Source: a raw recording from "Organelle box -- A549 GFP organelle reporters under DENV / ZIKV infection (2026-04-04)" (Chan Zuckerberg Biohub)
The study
Live human A549 lung adenocarcinoma cells, each well carrying one GFP-tagged organelle marker, were imaged every 6 hours under three conditions: uninfected, dengue virus or Zika virus. For this marker there is one well per condition, with nine fields in each.

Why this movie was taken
It is one of the dengue fields (well C5) in a systematic collection, not chosen for what it shows. Left panel: GFP-tagged RPL36, a ribosome marker, as a maximum projection that may not span the whole cell depth. Right panel: label-free phase of the same field, one plane. Five frames, at 0, 6, 12, 18 and 24 h after the first; filming began a few hours after virus was added, and the dose is not given. Scale 0.352 µm per pixel. Contrast is fixed, with gamma 0.7, and the brightest parts can saturate; bleaching, drift and focus are uncorrected. No channel reports which cells are infected, and cells can move, divide or detach unseen between frames. Fields of one well may overlap and are not independent replicates.

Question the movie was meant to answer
Over 24 h in a dengue-exposed well, what happens, if anything, to the RPL36 signal and to the cells' number and shape, and does it differ from the uninfected and Zika wells?

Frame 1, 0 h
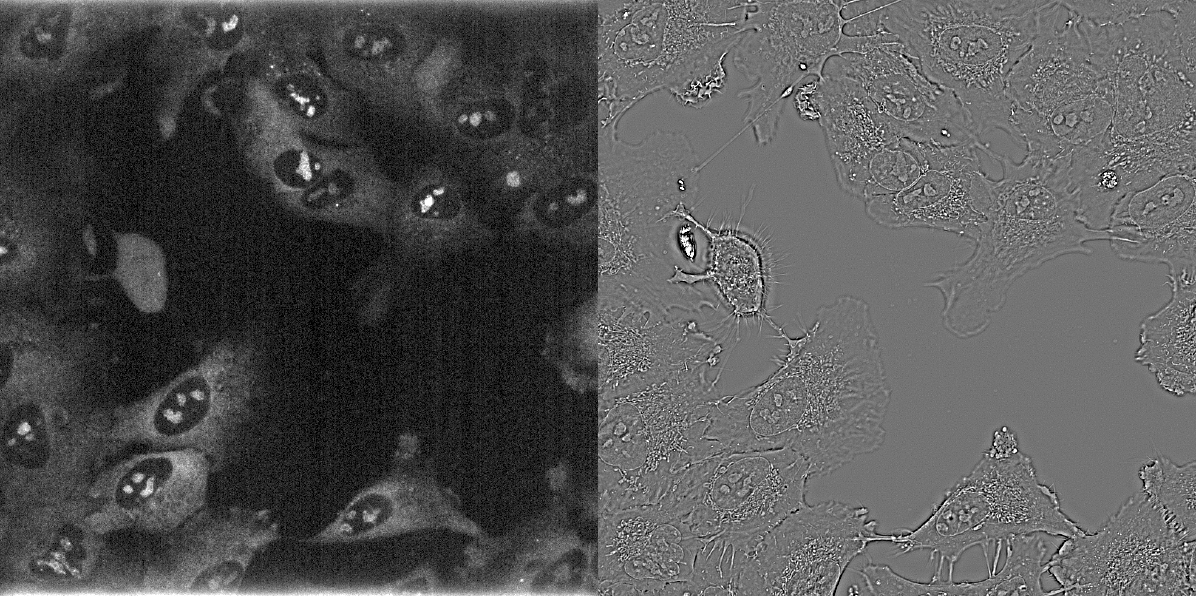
These A549 cells carry GFP on RPL36, a protein of the large (60S) ribosomal subunit, so the marker follows both ribosome production and the finished pool. From other work, RPL36 is made in the cytoplasm, imported into the nucleus and built into pre-60S particles in nucleoli, which are then exported to translate mRNA. Dengue's RNA genome must be translated by these same ribosomes, largely at the ER, and in A549 and other human cells dengue represses host translation initiation while viral protein synthesis goes on [PMC5225315]. The experiment asks whether infection alters this distribution, or cell number and shape.

A few hours after virus was added, most cells look healthy and ribosome production shows no sign of disturbance: several compact nucleoli shine inside each dark nucleoplasm, with a diffuse ribosomal haze in the cytoplasm. The haze fades in the lamellae, probably because they are so thin. Cells are flat, granular and well spread around an open, cell-free area covering roughly a third of the field, into which some extend broad lamellae. A little dead material is already present: a granular ball about 7 µm across, filled with RPL36, sits on the sheet.

One compact cell bristling with fine fibres has evenly spread RPL36 and no visible nucleus or nucleoli. It is probably in mitosis, when nucleoli disassemble and the rounding cell leaves retraction fibres. Uninfected fields contain similar cells at the same time, so it needs no viral cause, though rounding from stress is possible. Nucleolar brightness varies between cells, but without an infection reporter this cannot be attributed to dengue.

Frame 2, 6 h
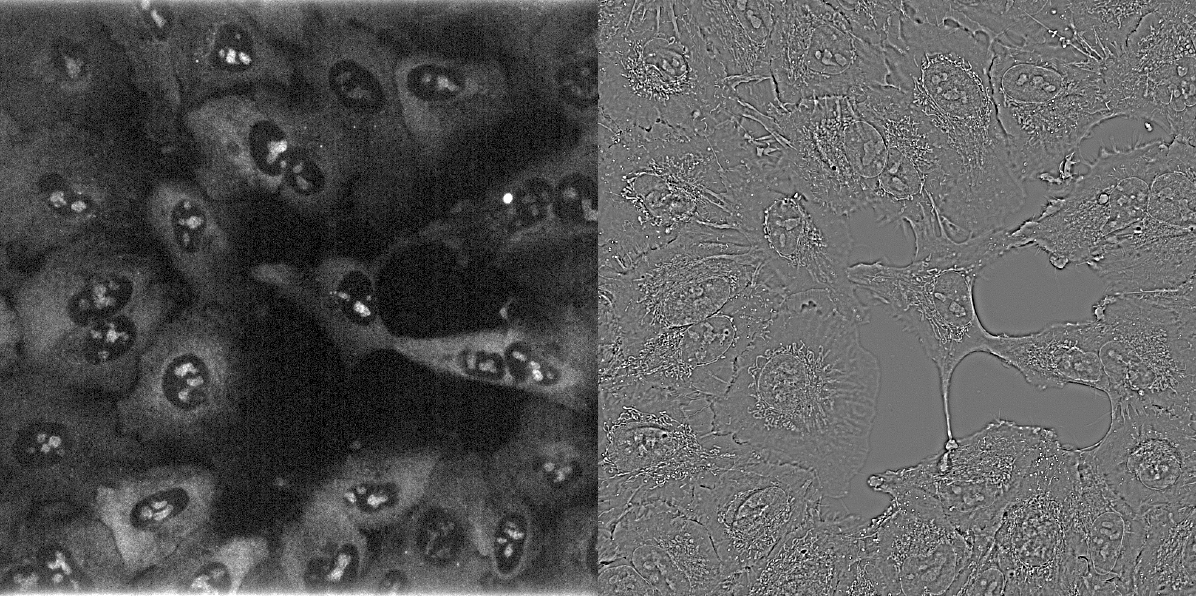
The cells are closing the open area by migrating and spreading, and their nucleoli stay loaded with RPL36. The open area has shrunk from roughly a third of the field to about an eighth: one cell advances behind a broad, fan-shaped lamella, while others bridge the remaining spaces with thin processes and smoothly concave edges, suggesting actomyosin tension between adhesions. More nuclei are visible, about 30 against just over 20, which division, immigration or both could explain.

The compact cell is gone, and two closely apposed nuclei, each with several nucleoli, lie in spread cytoplasm near its former position. A thin sharp line runs between them in phase, as expected at a border between two cells, so a single binucleate cell is less likely. They may be the compact cell's daughters, which would favour mitosis over stress, but six hours unseen leaves their lineage unproven; they could also be neighbours that moved in.

RPL36 still concentrates in compact nucleoli within dark nucleoplasm, with cytoplasmic haze around them, so there is no sign of gross nucleolar disruption or ribosome loss. No blebbed, refractile dead cell lies on the sheet now, but one smooth body about 4 µm across, packed with RPL36, is pressed against an intact nucleus and could be engulfed debris. Infection may be too early or too sparse to show; this distribution cannot report translation rate or exclude dengue.

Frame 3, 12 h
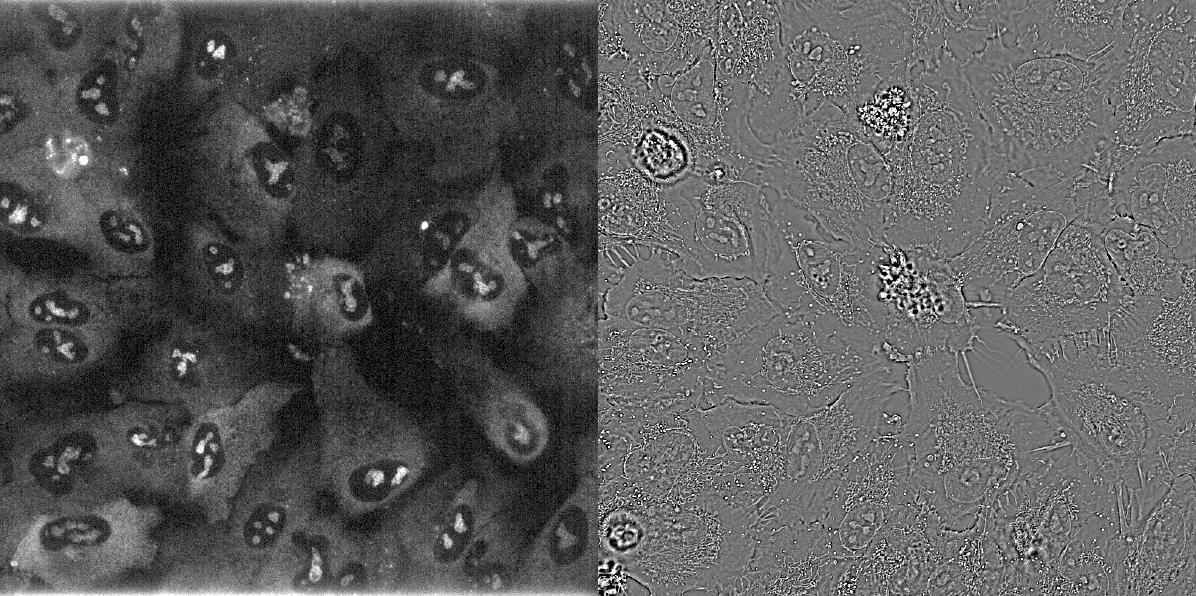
The sheet is nearly closed, and dying cells or their remains become conspicuous. Migrating, spreading cells have filled most of the open area, leaving one small gap, about 1% of the field, crossed by thin straight fibres, probably retraction fibres.

Several compact, blebbed bodies or granule clusters now lie among the flat cells, where 6 h earlier there were no such large bodies. In at least three, RPL36 sits in scattered puncta with no recognisable nucleus or nucleoli, as expected if ribosome-rich cytoplasm is parcelled into apoptotic bodies. The central cluster abuts a cell whose nucleus and nucleoli are intact, so it is probably a neighbour's debris resting on that cell or being engulfed, although blebbing or vacuolation of that cell itself is possible.

A second dengue field shows the same surge of blebbed bodies at 12 h, whereas two uninfected fields have none and two Zika fields few or none. Ordinary turnover is therefore a poor explanation, and dengue-driven killing is plausible, but with one well per condition and no infection reporter a well effect cannot be excluded. Attached cells still concentrate RPL36 in nucleoli with cytoplasmic haze, so ribosome production shows no gross, field-wide collapse.

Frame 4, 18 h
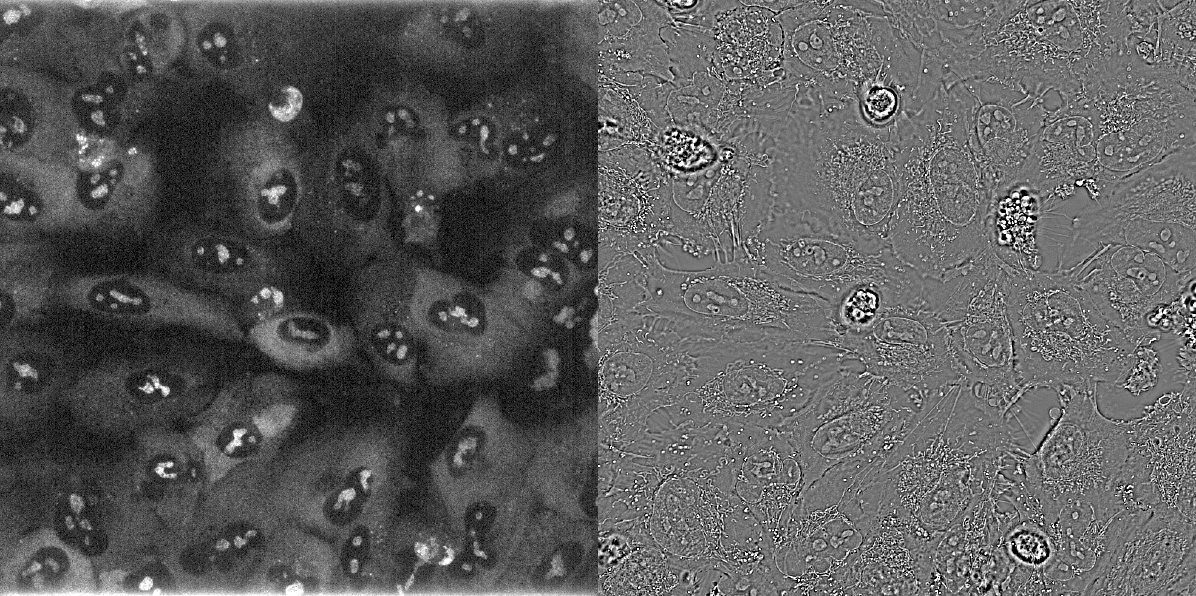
Cell death and clearance probably continue in the sheet, while the survivors keep their ribosome factories. Several compact or blebbed bodies are again present, and at least one lies where none was seen at 12 h. Their RPL36 sits in clumps, puncta or a bright crescent without a normal nucleus, consistent with condensed or fragmented cytoplasm, though focus and stacking of debris could contribute. Another shrunken, granular remnant lies in an opening with no recognisable nucleus.

The gap left at 12 h has closed, but a few new small openings have appeared, some with concave borders beside these bodies, so the open area stays at roughly 2% of the field. Dying cells probably detached or retracted there, though migration of their neighbours could also open gaps.

The central cell bearing debris, if the same one, still has an intact nucleus and nucleolus, and a compact body now lies just beside it, favouring a neighbour's remains over its own death. Other attached cells retain bright, varied nucleoli and cytoplasmic haze, with no field-wide ribosome loss. At this time two uninfected fields still show no blebbed bodies, a second dengue field shows many, and one of two Zika fields has begun to show several. That fits delayed killing by the viruses better than background turnover, although it rests on one well per condition.

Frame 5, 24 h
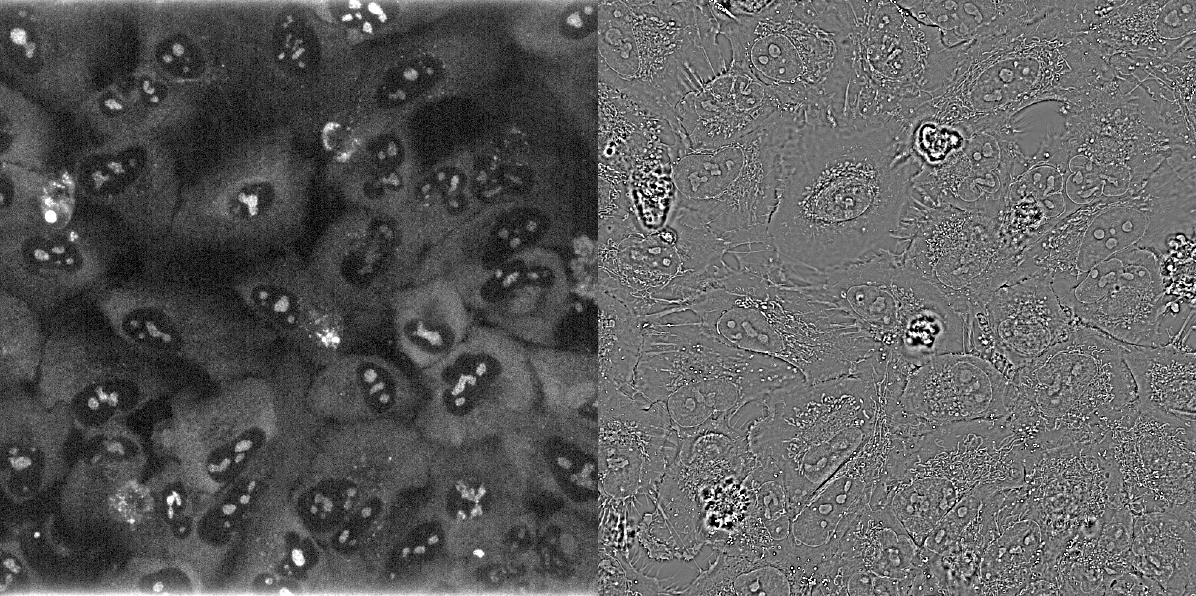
The surviving cells have resealed the largest opening seen at 18 h, and neighbours now occupy most of the space around the granular remnants. A few small gaps remain, one near the upper edge and one with retraction fibres beside a blebbed body near the lower left, so the sheet is almost closed rather than sealed. Dead material persists as blebbed or granular bodies with RPL36 in puncta, clumps or a rim, covering about 3% of the field, so death has not outpaced spreading and cell replacement.

Several nuclei are lobed or kidney-shaped, as some already were at 12 and 18 h. One curves around a patch of RPL36-rich cytoplasm, as a nucleus there did at 18 h. In other work, flaviviruses gather ER into large replication compartments beside the nucleus [PMC10754076], so infection is a possible guess. However, uninfected cells at 24 h also have lobed nuclei, some with ribosome-rich cytoplasm in the notch, so A549's naturally irregular nuclei explain the shape equally well.

Most nuclei keep bright nucleoli and cytoplasmic haze remains, with mean levels no lower than at the start and similar to uninfected cells, so by 24 h there is no gross loss of RPL36 or of attached cells. Death does differ: a nearly closed uninfected field has no blebbed bodies at this time, while this and a second dengue field, and at least one Zika field, have several.

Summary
RPL36 is imported into the nucleus, assembled into large ribosomal subunits in nucleoli and exported to the cytoplasm, where dengue's genome must also be translated. Throughout the movie, attached cells keep bright nucleoli in dark nucleoplasm and a cytoplasmic haze, so the marker shows no gross breakdown of ribosome assembly. It does not measure translation, which dengue can repress in A549 cells [PMC5225315], and nucleoli can stay normal in shape for days after a ribosomal protein is depleted [PMC4897761].

At 0 h the cells border an open area of roughly a third of the field, and one compact cell without visible nucleoli is probably in mitosis. By 6 h migration and spreading cut the gap to about an eighth, and by 12 h to about 1%. One small granular body with RPL36 is present at 0 h, but large blebbed remains with RPL36 in puncta appear between 6 and 12 h and persist to 24 h, with small openings that close and reopen among them. Visible nuclei roughly double, from about 20 to just over 40, through division, immigration or both.

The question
Across all five frames RPL36 keeps its nucleolar and cytoplasmic distribution. Its mean level in cells and in nucleoli does not fall and matches two uninfected fields, so no field-wide effect of dengue on this marker is seen; effects in a minority of cells could be hidden. Nuclear number rises. Cells spread and close the gap (0 to 12 h), then crowd; nuclei are often lobed, but so are uninfected ones.

Cell death is what differs. Large blebbed bodies number about one, none, five, six and seven over the five frames here and follow the same course in a second dengue field. Two uninfected fields have none at any time, including one that is nearly closed by 24 h. In two Zika fields they come later, mostly from 18 h, and are fewer in one. This points to virus-associated death, earlier in the dengue well than in the Zika well. It remains an association: there is one well per condition, the uninfected fields began sparser, fields may overlap, and no reporter identifies infected cells. The dose is also unknown; in other work dengue killed from a few to about 16% of A549 cells by 48 h, depending on dose [PMC3817122].

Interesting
First, death appears without any collapse of RPL36 in the neighbours. Either only a minority of cells is infected far enough to die, or infected cells keep normal-looking nucleoli until they die. Staining for NS3 or double-stranded RNA with a caspase reporter would separate these.

Second, granular remains lie against flat cells with intact nuclei and nucleoli from 12 to 24 h, and a bright RPL36 body is pressed against a nucleus at 6 and 12 h. Neighbours may be engulfing apoptotic debris, as airway epithelial cells can [PMC7448217]. The contact is clear but uptake is uncertain. Imaging every few minutes in three dimensions, with a pH-sensitive label on dying cells, would separate uptake from contact.

Third, an RPL36-rich patch lies against a curved nucleus at 24 h, with a similar one at 18 h. It could be ribosome-bearing ER gathered at a dengue replication site, but uninfected cells show ribosome-rich cytoplasm in nuclear notches too, so confidence in an infection link is very low. ER and double-stranded RNA staining in all three wells, with blinded nuclear-shape scoring, would test it.

